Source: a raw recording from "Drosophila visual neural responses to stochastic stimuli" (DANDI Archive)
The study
The authors alter ion channel expression in single neuron types of the fly motion-detection circuit and ask how the timing of excitatory and inhibitory inputs bears on the speed tuning of motion detection. Neurons are imaged by two-photon microscopy in the optic lobe of living flies viewing visual stimuli. Mi1 neurons are excitatory medulla inputs to the direction-selective T4 cells.

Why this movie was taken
It is one of many recordings collected to compare responses of manipulated and control neurons. This female fly overexpresses the potassium channel slowpoke in Mi1 (Mi1_GC6f_slo); other files show control flies (Mi1_GC6f). One grey panel shows GCaMP6f fluorescence (brighter when calcium rises; 930 nm excitation). The clip is an excerpt, raw frames 4109-4888 of 10105, with 4 averaged per movie frame: 195 frames, about 0.31 s apart, 0 to 59.69 s, using the stated 13 Hz rate (a series header says 3 Hz, taken to be an error). Averaging hides faster changes. The stimulus during the clip is not stored; horizontal stripes or uniform flicker are probably stray stimulus light. Stored frames appear already motion-corrected, so black margins and jumps may occur. Contrast is fixed, with 1 px smoothing, 2x enlargement and no bleaching correction. Scale not recorded; orientation may be rotated or mirrored. The clip was not chosen for its content and may be uneventful.

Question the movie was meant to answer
Does fluorescence of the Mi1 neurons change over the minute, and if so where, when, and together or separately across the field?

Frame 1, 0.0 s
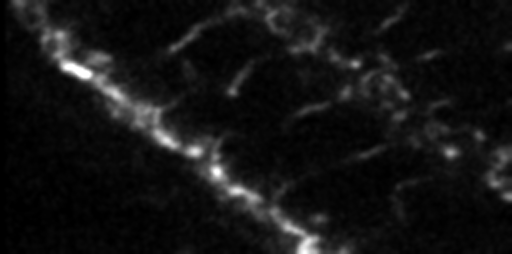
Mi1 neurons repeat once per column across the fly's medulla, each sending a thin neurite through the layers with arbors in M1, M5 and M9–M10. From other work, L1 releases glutamate that inhibits Mi1, so brightening relieves this inhibition, Mi1 depolarises in a graded way, calcium enters, and its cholinergic terminals in M10 excite T4 dendrites. Here Mi1 also overexpresses slowpoke, a BK channel that passes potassium when calcium and depolarisation coincide. The extra current may curtail or quicken depolarisation, and thereby shift when excitation reaches T4; the study asks whether such timing sets speed tuning.

In this frame, a dense, nearly continuous band of arbors from neighbouring columns is probably the M9–M10 terminal layer. The looser, ring-like arbors across the neuropil are probably M5, although M1 is possible without a depth reference. The short, thin segments between them are probably Mi1 neurites crossing the optical plane, so few can be followed from layer to layer.

GCaMP6f is brightest in the dense band, especially in one stretch near its end. That could mean higher calcium, but also more sensor or more membrane in focus. A single frame cannot separate these, so it serves only as the reference.

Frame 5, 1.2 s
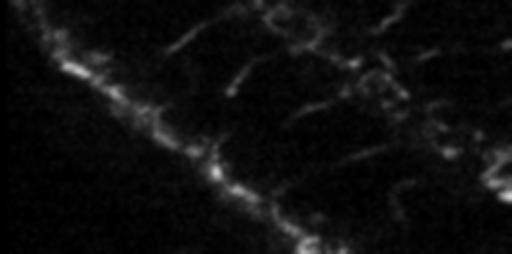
Calcium probably falls in the Mi1 terminals of many columns together. GCaMP6f in the dense band holds or rises slightly until 0.6 s, then drops over the next 0.6 s along almost its whole length. GCaMP6f decays over a few hundred milliseconds, so this pace fits a fall in calcium, for example if dimming across the visual field let L1 inhibit Mi1 again. The added slowpoke current could hasten repolarisation, but this clip cannot show that without a control.

The presumed M5 arbors do not follow: most keep their brightness, and one ring at the far end of that layer brightens. Calcium may be regulated separately in each layer, but a small shift in focal depth is a serious alternative. That ring also changes outline, and a neurite joining the band fades while others between the layers become clearer. Bleaching is unlikely, as it would not spare one layer or act this abruptly. Recovery of the band with the same outlines would favour calcium.

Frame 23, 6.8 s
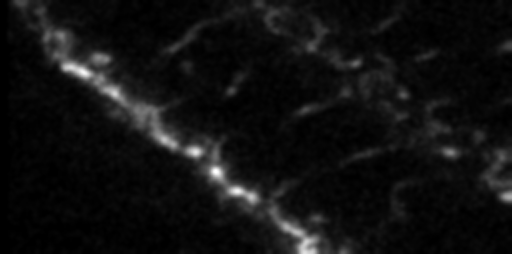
Calcium probably rises again in the Mi1 terminals of many columns at once, after several seconds at a low level. GCaMP6f in the presumed M9–M10 band keeps falling until about 3 s and stays low with only small fluctuations until 5.8 s. It jumps by about two thirds at 6.2 s and climbs a little further by 6.8 s along nearly its whole length, in the same varicosities, which strengthens the calcium reading. A brightening across much of the visual field could do this: less glutamate from L1 would close GluClα chloride channels on Mi1, letting it depolarise and release more acetylcholine onto T4.

Most presumed M5 arbors take part this time, but more slowly: they dim after the terminals fall, are faintest at 5.8 s, and recover by 6.5 s, about 0.3 s after the terminals. So depolarisation may raise calcium in both layers. The ring at the far end of that layer instead fades just before the rise and does not recover with it, and one neurite between the layers fades to a short stub. Such exceptions could reflect local calcium, but a tilt or shift of the focal plane would also produce them, so movement probably contributes.

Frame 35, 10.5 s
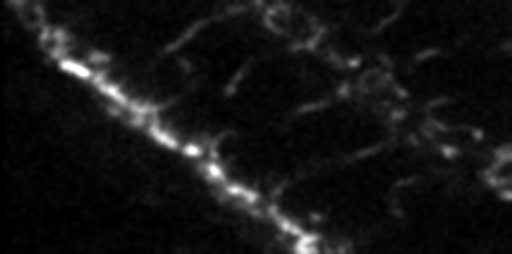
Calcium in the Mi1 terminals probably dips slightly and recovers across many columns together, now on a scale of one to two seconds. GCaMP6f in the presumed M9–M10 band holds until 7.4 s, is about 13% lower by 8.0 s, returns by 9.2 s and, after a slight sag, is stronger at 10.5 s than at 6.8 s. The same varicosities persist throughout. In other flies, a steady full-field light step gives Mi1 a calcium peak that relaxes to a plateau within 2 s (PMC6845231). These terminals instead keep climbing for over four seconds, so several seconds of flicker or motion relieving L1 inhibition is a better guess than a single step, though the stimulus is unknown.

The presumed M5 arbors share the dip near 8.0 s and then brighten with the terminals, reaching a peak at 9.5 s, which supports depolarisation raising calcium throughout the cells. Movement could also make both layers dip and recover together, because several neurites between the layers fade and return in step with M5. It explains less easily the steady climb that follows.

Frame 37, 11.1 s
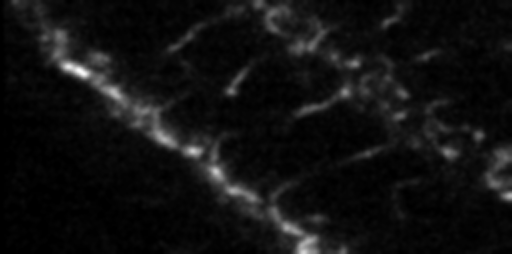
Calcium probably falls again in the Mi1 terminals of many columns, ending the peak at 10.5 s. GCaMP6f in the presumed M9–M10 band slips slightly by 10.8 s, then drops more steeply by 11.1 s along nearly its whole length, while the same varicosities remain in place. The steep step fits GCaMP6f decay once calcium entry slows, as would happen if L1 glutamate hyperpolarised Mi1 and less transmitter reached T4.

Movement probably exaggerates the later step. Between 10.8 and 11.1 s several Mi1 neurites between the layers become brighter and sharper, two of them by more than half, and arbors in the presumed M5 layer brighten by about 15% and change outline. A cell-wide fall in calcium would not brighten the neurites, so a focal shift deserves more weight, although a brief response in the outer layer to the same light change is possible. Because M5 had climbed with the terminals before 10.5 s, this one opposite step does not show that the layers run independently; M5 may fall later.

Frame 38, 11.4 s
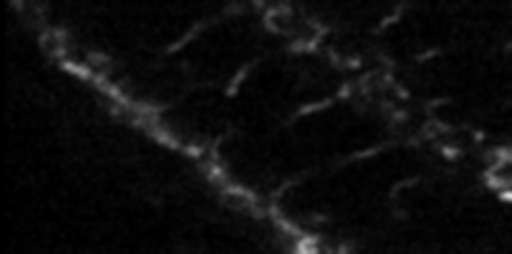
Calcium probably continues to fall in the Mi1 terminals of many columns, extending the decline that began after 10.5 s. GCaMP6f in the presumed M9–M10 band drops by a further 35–45% at most of its varicosities, while the terminal cluster at the opposite end loses only about a tenth and stays bright. Fluorescence is still falling steeply, as expected if calcium entry has slowed and the sensor is releasing calcium. The unequal drop could reflect columns receiving different light histories, but focus could also cause it: part of the band changes from distinct processes to a diffuse sheet.

The presumed M5 arbors now fall too, by about a quarter, and most neurites between the layers lose a similar share, one step after the terminals began their steep drop. A shared hyperpolarisation reaching the sensor more slowly in thin arbors would look like this. So would the end of a brief focal shift, since M5 and the neurites had brightened together at 11.1 s. Concentration of voltage-gated calcium channels at release sites, as known for other fly synapses, could make terminal calcium swing more than calcium in M5.

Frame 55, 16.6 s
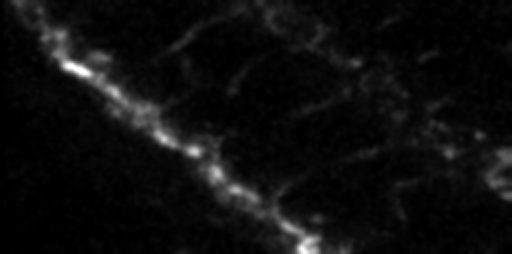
Calcium probably rises again in the Mi1 terminals of many columns together, after about four seconds at a low level. GCaMP6f in the presumed M9–M10 band falls a little further by 12.3–13.2 s and stays low, with only slight brightening of some varicosities by 15.7 s. From 16.0 to 16.6 s almost the whole band climbs in steps to nearly twice its low level, in the same varicosities. This low phase and rebound resemble those ending at 6.2 s, about 10 s earlier, so a slow repeating light change relieving L1 inhibition is possible. Two cycles, with an extra dip at 8.0 s, cannot establish a period.

The presumed M5 arbors reach their own low level by 12.3 s, about a second after the terminals' steep fall. They then dim slightly further, with several neurites, as the terminals begin to brighten. At 6.2 s they likewise lagged the terminals before recovering, so they may simply respond later here. Their extra loss as the terminals climb is not predicted by shared depolarisation, so a focal shift, perhaps from brain movement, probably contributes and may exaggerate the terminal rise, although layer-specific calcium remains possible.

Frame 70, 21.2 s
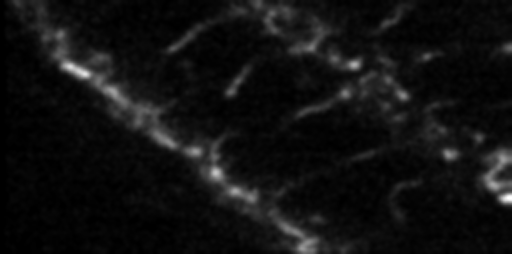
Calcium probably falls again in the Mi1 terminals of many columns, ending about four seconds at a high level. GCaMP6f in the presumed M9–M10 band reaches its high level at 16.9 s, dips by about a fifth for one step at 18.2 s, is back by 18.8 s, then drops along nearly its whole length by 21.2 s. The rise, brief dip and fall each come about 10 s after their counterparts at 6.2, 8.0 and 11.1 s, and the first fall at 1.2 s fits too. So the dip is probably part of the cycle, favouring a repeating stimulus that modulates L1 inhibition of Mi1.

The presumed M5 arbors join the high phase, rising by about two thirds between 16.6 and 17.8 s, later and less than the terminals. Then, as the terminals fade at 21.2 s, they brighten further with several neurites and especially the far ring. This surge also accompanied the fall at 11.1 s. Because it is tied to the fall, random brain drift explains it poorly; stimulus-locked movement or a brief outer-layer response to the light change remains possible. The ring's altered outline still points partly to focus.

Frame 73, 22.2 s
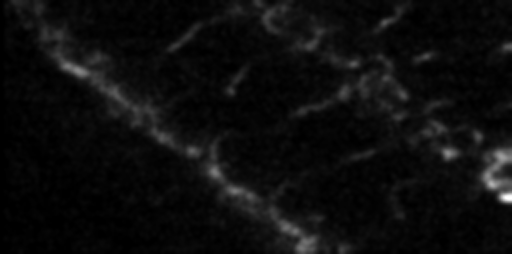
Calcium probably keeps falling in the Mi1 terminals of many columns, with the steepest part already over. GCaMP6f in the presumed M9–M10 band drops most by 21.5 s, then more gradually to 22.2 s, when the same varicosities are still traceable but faint. This slowing is expected as calcium is cleared and the sensor unbinds toward a low baseline. It also follows the decline after 11.1 s by about 10 s, supporting a repeating drive. Renewed L1 inhibition would leave Mi1 hyperpolarised and releasing less acetylcholine onto T4; slowpoke channels should also close as calcium and voltage fall, though the clip cannot show this.

The presumed M5 layer trails the terminals: it stays bright to 21.5 s and then loses about a third by 22.2 s, so its surge at 21.2 s is brief. The far ring is later still, climbing to its peak at 21.8 s and remaining bright at 22.2 s. Staggered peaks would fit local calcium better than one focal step, but an arbor beside that ring becomes clearer at 21.5 s and then changes outline, so focus probably still contributes.

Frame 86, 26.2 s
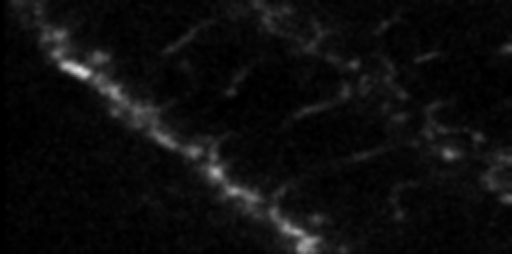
Calcium in the Mi1 terminals probably begins another shared rise after about four seconds near baseline. GCaMP6f in the presumed M9–M10 band fluctuates only slightly until 25.5 s, then brightens along most of its length by 26.2 s, in the same varicosities. This is the third such rebound, about 10 s after the rises near 16 and 6 s, which strengthens the case for a repeating light change that relieves L1 inhibition and lets Mi1 excite T4 again.

Most presumed M5 arbors lose further signal just after 22.2 s and then stay low, like the terminals. The far ring follows a different course: it loses more than half its signal in uneven steps by 23.7 s, then stays fairly level until a smaller loss near 25.8 s. Most of its loss therefore comes well before the terminals brighten, and a focal shift at the terminal rise cannot explain it. Its largely preserved outline fits calcium falling over a second or two, perhaps in an off-target labelled cell responding to dimming, though movement is also likely, because the first step is shared by the whole layer.

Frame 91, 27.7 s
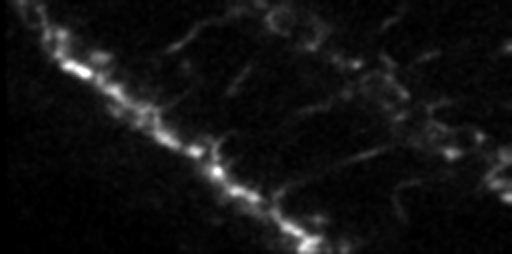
Calcium in the Mi1 terminals probably keeps rising across many columns, as expected if light continues to relieve L1 inhibition. GCaMP6f in the presumed M9–M10 band climbs through 26.8–27.1 s, drops at 27.4 s and is higher than before at 27.7 s, in the same varicosities. The drop falls close to where the earlier cycles dipped, but it recovers within about 0.3 s rather than more than a second. The terminals also briefly regain their more diffuse 26.2 s outlines, then sharpen again, so a focal shift probably contributes and this is weak evidence for a repeated calcium dip.

Several presumed M5 arbors now brighten too, much as at 10.5 s, which fits depolarisation spreading through Mi1. The far ring also regains brightness during the terminal rise, weakening my suggestion at 26.2 s that it belongs to an off-target cell responding to dimming. Neurites between the layers are mixed: one fades while others become clearer, so focus still limits comparison of layers.

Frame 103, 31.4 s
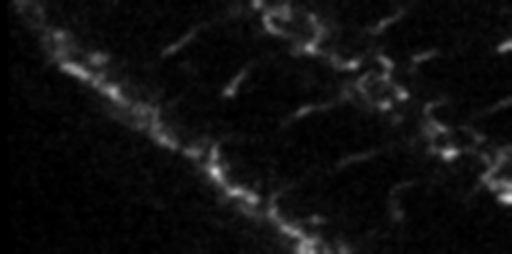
Calcium in the Mi1 terminals of many columns probably falls together again, ending the high phase that began near 26.2 s. GCaMP6f in the presumed M9–M10 band peaks around 28.3 s, sags by about a quarter at 28.9 s and is fairly bright again until 30.8 s, then drops sharply along nearly its whole length by 31.4 s. This third 10 s return, after the falls at 21.2 and 11.1 s, strengthens the case for a repeating light change that renews L1 inhibition of Mi1 and reduces its excitation of T4. The presumed M5 arbors and neurites sag at 28.9 s as well, so a calcium dip and movement cannot be separated there.

Across the rest of this high phase M5 stays about 1.5 times its low level, which supports depolarisation raising calcium throughout Mi1. It then surges further at 31.1 s, just before the terminals drop, and remains bright at 31.4 s while they fade. The same late surge came at 11.1 and 21.2 s. Another neurite loses its connection to the band, so stimulus-locked movement probably contributes, though M5 could also carry a brief extra response at the light change.

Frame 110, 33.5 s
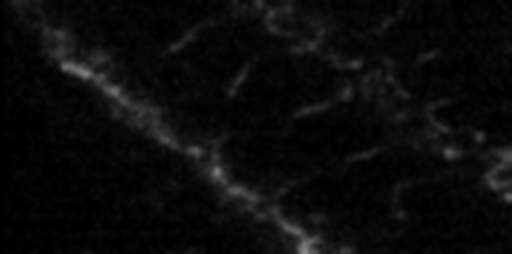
Calcium in the Mi1 terminals probably recovers partly and then declines again, so this low phase is less settled than the earlier ones. GCaMP6f in the presumed M9–M10 band falls further by 31.7 s, climbs modestly along much of its length between 32.0 and 33.2 s, and fades by 33.5 s, with the same varicosities traceable throughout. A brief partial release from L1 inhibition could do this, but so could movement, and the roughly 10 s cycle does not predict it.

The presumed M5 arbors stay bright until 31.7 s, when the terminals have already dimmed, then lose much of their signal together by 32.0 s. Their outlines change in the same step: a ring blurs, the far arbor shifts, and a neurite nearer the terminals lengthens. A focal shift therefore probably explains part of this loss. But M5 also fell about a second after the terminals at 12.3 s and 22.5 s, so a later calcium fall in M5 is possible too. By 33.5 s both layers are dim, so the M5 surge at 31.4 s is a brief event rather than a lasting opposition between the layers.

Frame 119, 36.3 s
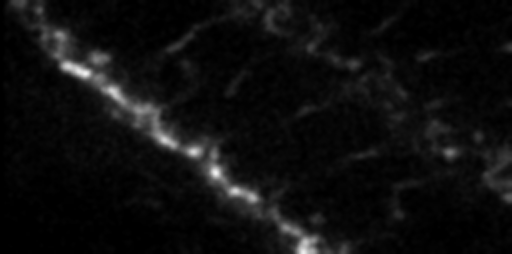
Calcium in the Mi1 terminals of many columns probably rises together again, ending about five seconds at a low level. GCaMP6f in the presumed M9–M10 band only fluctuates until 35.7 s, then nearly doubles along most of its length by 36.3 s, in the same varicosities. The terminal cluster at the far end, bright throughout, gains only about a quarter. This fourth rebound comes about 10 s after those at 26.2, 16.6 and 6.8 s, so the partial recovery around 33 s did not reset the cycle. That favours an external light rhythm relieving L1 inhibition, although an internal rhythm cannot be excluded without the stimulus record. Stray light is unlikely, because the tissue around the band stays dark.

The presumed M5 arbors barely take part yet. After a brief brightening at 34.2–34.5 s, they fade by 35.7 s and regain only about a tenth by 36.3 s; the far ring stays dim. They also lagged the terminals in earlier rises, so this may be delay rather than independence. One neurite between the layers fades while another stays clear and the band sharpens, so a focal shift may exaggerate the terminal rise.

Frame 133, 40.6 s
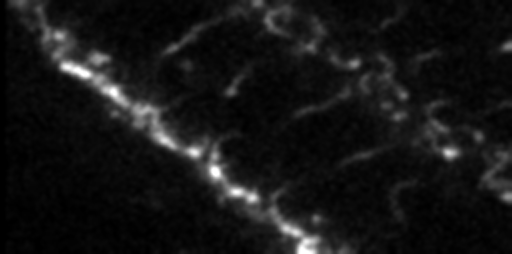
Mi1 terminals in many columns probably stay at high calcium through this interval, as expected while the visual drive keeps relieving L1 inhibition. GCaMP6f in the presumed M9–M10 band is slightly weaker at 37.8 s and recovers by 38.5 s, near the point where earlier high phases dipped. It then sags by about a fifth at 39.7–40.0 s and rebounds along most of its length by 40.6 s, in the same varicosities.

The presumed M5 arbors join the high phase with a short delay, rising by about half between 36.3 and 37.5 s, which supports depolarisation raising calcium throughout Mi1. The sag at 39.7 s is different: as the terminals dim, M5 and several neurites flare, one neurite by more than half, and at 40.0 s they drop back before rising again with the terminals at 40.6 s. This flare resembles those at 11.1, 21.2 and 31.4 s, yet it comes about a second before the expected fall and the terminals recover from it. Movement that brings M5 into better focus and the terminals out of it is therefore a good explanation, at least here. The expected fall of the terminals, about 10 s after 31.4 s, has not yet begun.

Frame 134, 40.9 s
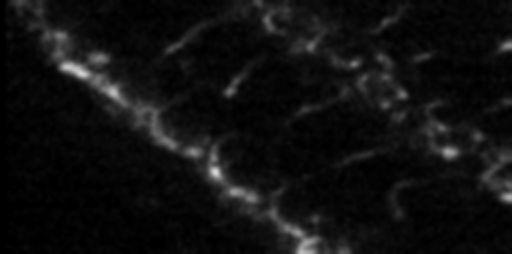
Calcium in the Mi1 terminals of many columns probably falls together again, as expected if the visual change lets L1 glutamate hyperpolarise Mi1, reducing its excitation of T4. GCaMP6f in the presumed M9–M10 band drops along nearly its whole length within 0.3 s, by a quarter to nearly half depending on the stretch, while the varicosities stay in place. This is the fifth such fall, counting the one at 1.2 s, and again comes about 10 s after the last, so an external light rhythm remains the best explanation.

One curved neurite keeps its outline and much of its brightness while the varicosity it joins dims, so loss of focus alone is unlikely there. Elsewhere focus still matters: a stretch of filled terminals thins to a loop, and one short neurite brightens slightly.

The presumed M5 arbors fall too, by about a fifth as a group, roughly half the terminals' proportional loss. That fits the joint depolarisation suggested at 40.6 s ending in both layers, with calcium falling less or more slowly in M5 than at the terminals. The far ring does not fall.

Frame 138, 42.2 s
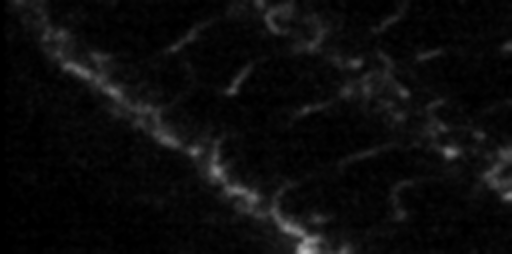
Calcium in the Mi1 terminals of many columns probably continues down toward its low level, as expected if renewed L1 inhibition keeps Mi1 hyperpolarised and its excitation of T4 reduced. GCaMP6f in the presumed M9–M10 band drops clearly again by 41.2 s, roughly levels off until 41.8 s, then weakens further by 42.2 s in the same varicosities. The steep phase is therefore largely over within about 0.6 s, and the slower tail resembles the one about 20 s earlier, consistent with calcium clearance and sensor unbinding.

Several presumed M5 varicosities now dim too, mostly at 41.2 s, one step after the terminals began falling. This gives some support to the 40.9 s idea that M5 calcium falls later or more slowly. However, a terminal loop blurs into a diffuse patch in that same step, so focus may account for part of the loss in both layers. Most neurites between the layers fade less, and one joining the band becomes clearer by 41.8–42.2 s, so bleaching or a general loss of signal is unlikely.

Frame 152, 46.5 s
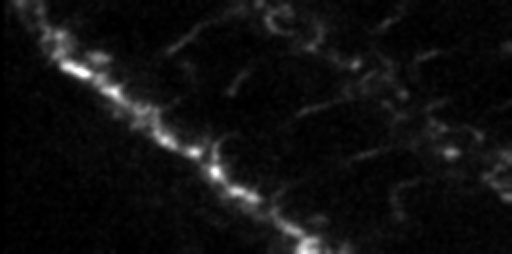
Calcium in the Mi1 terminals of many columns probably rises together again after about four seconds near its low level. GCaMP6f in the presumed M9–M10 band changes little until 45.8 s, apart from small fluctuations in a few varicosities, then about doubles along most of its length by 46.5 s, in the same varicosities. This fifth rebound again comes about 10 s after the last, supporting an external light rhythm that relieves L1 inhibition and lets Mi1 release more acetylcholine onto T4. The rebound's size shows no obvious run-down over the cycles, so the terminals' calcium response and the sensor hold up.

The presumed M5 arbors join with a delay: they dip slightly to 46.2 s as the terminals begin to brighten, then gain about 40% by 46.5 s, across most of the layer. This again fits depolarisation raising calcium in both layers, less strongly in M5. The far ring dims by about a third at 45.8 s, just before the rise, and does not recover fully. One neurite between the layers fades while a curved one joining the band becomes clearer, so movement probably contributes, perhaps locked to the stimulus.

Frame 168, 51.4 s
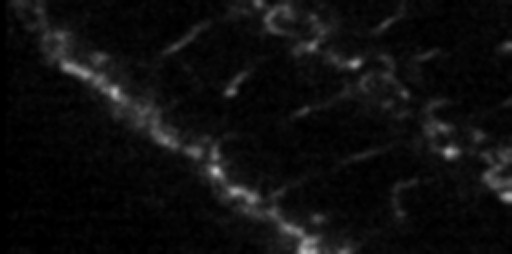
Calcium in the Mi1 terminals of many columns probably falls together again, after staying high for about four seconds. GCaMP6f in the presumed M9–M10 band remains strong to 50.8 s, then drops along nearly its whole length by 51.4 s, in the same varicosities. This sixth fall comes about 10 s after the last, as expected if a repeating light change renews L1 inhibition of Mi1 and reduces its excitation of T4. A short dip of about a fifth occurs at 48.3 s, 2 s after the rise, as at 8.0 and 18.2 s, but the presumed M5 arbors and neurites dip with it, so movement could cause it.

Within the high phase, the brightest stretch dims slightly while a neighbouring varicosity brightens, so columns may differ locally, or focus may drift.

M5 fluctuates, weak at 49.8 and 50.5 s but clearly above its low level at 48.9–49.2 s. It brightens with the terminals at 50.8 s and then keeps that level while they fall, rather than rising in exchange for them. One neurite lengthens toward the band and a short one gains a bright tip, so stimulus-locked movement probably contributes, alongside possible slower calcium decay in M5.

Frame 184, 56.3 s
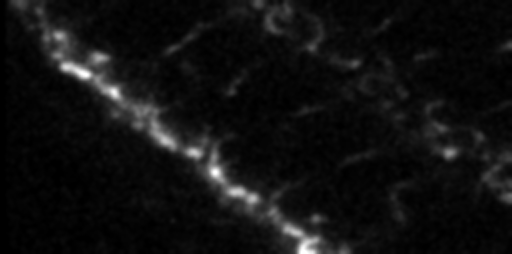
Calcium in the Mi1 terminals of many columns probably rises together again, after about four seconds at a low level. GCaMP6f in the presumed M9–M10 band dims a little further by 52.3 s and only fluctuates until 55.7 s. It then brightens strongly along nearly its whole length by 56.3 s, in the same varicosities. This sixth rebound, again about 10 s after the last, supports a repeating light change that relieves L1 inhibition and lets Mi1 excite T4. It also shows no obvious run-down.

The presumed M5 arbors hold their signal until 51.7 s and then lose about a third by 52.3 s, roughly a second after the terminals, as in earlier cycles. The far ring falls with them. Both brighten briefly at 52.9 s and then fluctuate at a low level. As the terminals rebound, M5 regains only about a fifth by 56.3 s, so any depolarisation reaching it shows later or more weakly there. Slower calcium handling in M5 would fit, though focus relaxing after stimulus-locked movement could look similar. Two neurites between the layers dim or shorten during the rebound, so some movement probably persists.

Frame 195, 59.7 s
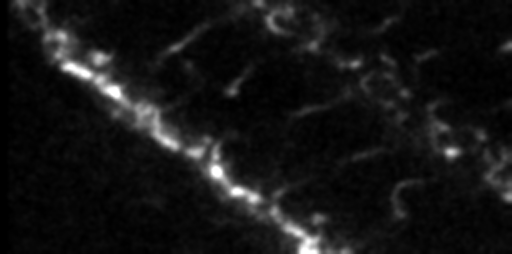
Mi1 terminals in many columns probably stay at high calcium to the end of the clip, as expected while the visual drive keeps relieving L1 inhibition and Mi1 keeps exciting T4. GCaMP6f in the presumed M9–M10 band climbs a little further by 57.5 s, weakens by about a tenth around 58.2 s, 2 s after the rise, then recovers in the same varicosities. That small dip is close to the flicker of the plateau. The next fall, expected near 61 s, lies beyond the clip.

The presumed M5 arbors brighten together by about half between 56.3 and 57.8 s and then stay mostly bright, later than the terminals, and several neurites, including a hooked one and a short one with a bright tip, become clearer. Calcium probably rises more slowly outside the terminals, but focus settling after the rebound could add to it.

Over the minute, then, the terminals rise and fall together about every 10 s, while M5 follows more weakly, with a delay, and with extra brightening around several terminal falls. Overexpressed slowpoke does not abolish these terminal signals, but its effect on their timing needs matched control flies.

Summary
Mi1 neurons repeat once per column in the fly medulla and excite T4. From other work, brightening reduces L1's glutamate inhibition of Mi1, so Mi1 depolarises, calcium enters its terminals and it releases acetylcholine onto T4. Slowpoke channels add a potassium current that could curtail this.

Here GCaMP6f in the dense terminal band, probably M9–M10, falls along almost its whole length around 1.2, 11.1, 21.2, 31.4, 40.9 and 51.4 s. It rebounds near 6.2, 16.6, 26.2, 36.3, 46.5 and 56.3 s, in the same varicosities, to about twice its low level. Calcium therefore probably alternates between roughly five seconds high and five seconds low across many columns, most likely driven by a repeating visual stimulus. Another recording of this fly and one of two control-fly recordings also alternate about every 10 s, so the rhythm does not need extra slowpoke.

Arbors in the looser layer, probably M5, share this cycle more weakly, about 1.4-fold, and lag the terminals by roughly half a second to a second. They also surge briefly around several terminal falls (11.1, 21.2, 31.4 s). Focal movement probably contributes.

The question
Yes: fluorescence changes, mainly in the presumed M9–M10 terminals, which rise and fall nearly together about every 10 s. The band is bright at 0.0 s, dim at 11.4 s, bright at 27.7 s, falling at 40.9 s and bright again at 59.7 s. Some stretches change less, notably the terminal cluster at one end. The presumed M5 arbors follow in the same sense, later and less regularly. The far ring does not: it peaks around 21.8 s and is dimmer afterwards.

The movie answers when and where the terminals change clearly. It answers only partly whether the layers differ in calcium, because outlines shift from frame to frame. It cannot identify the stimulus, and showing slowpoke's effect needs stimulus records and matched control flies.

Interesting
First, M5 lags the terminals and brightens briefly around their fall, along with neurites between the layers. This could mean slower calcium in M5, a response to the light change, or stimulus-locked movement. A similar flare at 39.7 s, from which the terminals recovered, favours movement, and in the other recording of this fly the two layers rise and fall closely together. Confidence is low. Volumetric imaging with a calcium-independent red marker in Mi1 would separate these.

Second, terminal fluorescence dips about two seconds into most high phases, clearly at 8.0, 18.2 and 48.3 s and faintly at 37.8 and 58.2 s. M5 and the neurites often dip too, so it could reflect stimulus structure or movement. Confidence is low. Averaging many cycles aligned to the stimulus, in slowpoke and control flies, would test it.

Third, the terminals stay high for four to five seconds without steady decay, and the rebounds show no run-down. In other flies Mi1 calcium peaks and relaxes to a plateau within 2 s of a steady light step (PMC6845231), so several seconds of flicker or motion is the likelier drive here, although slowpoke may also reshape the peak. I am fairly confident of the plateau, not its cause. Faster voltage and calcium imaging during steps and flicker, in both genotypes, would test it.

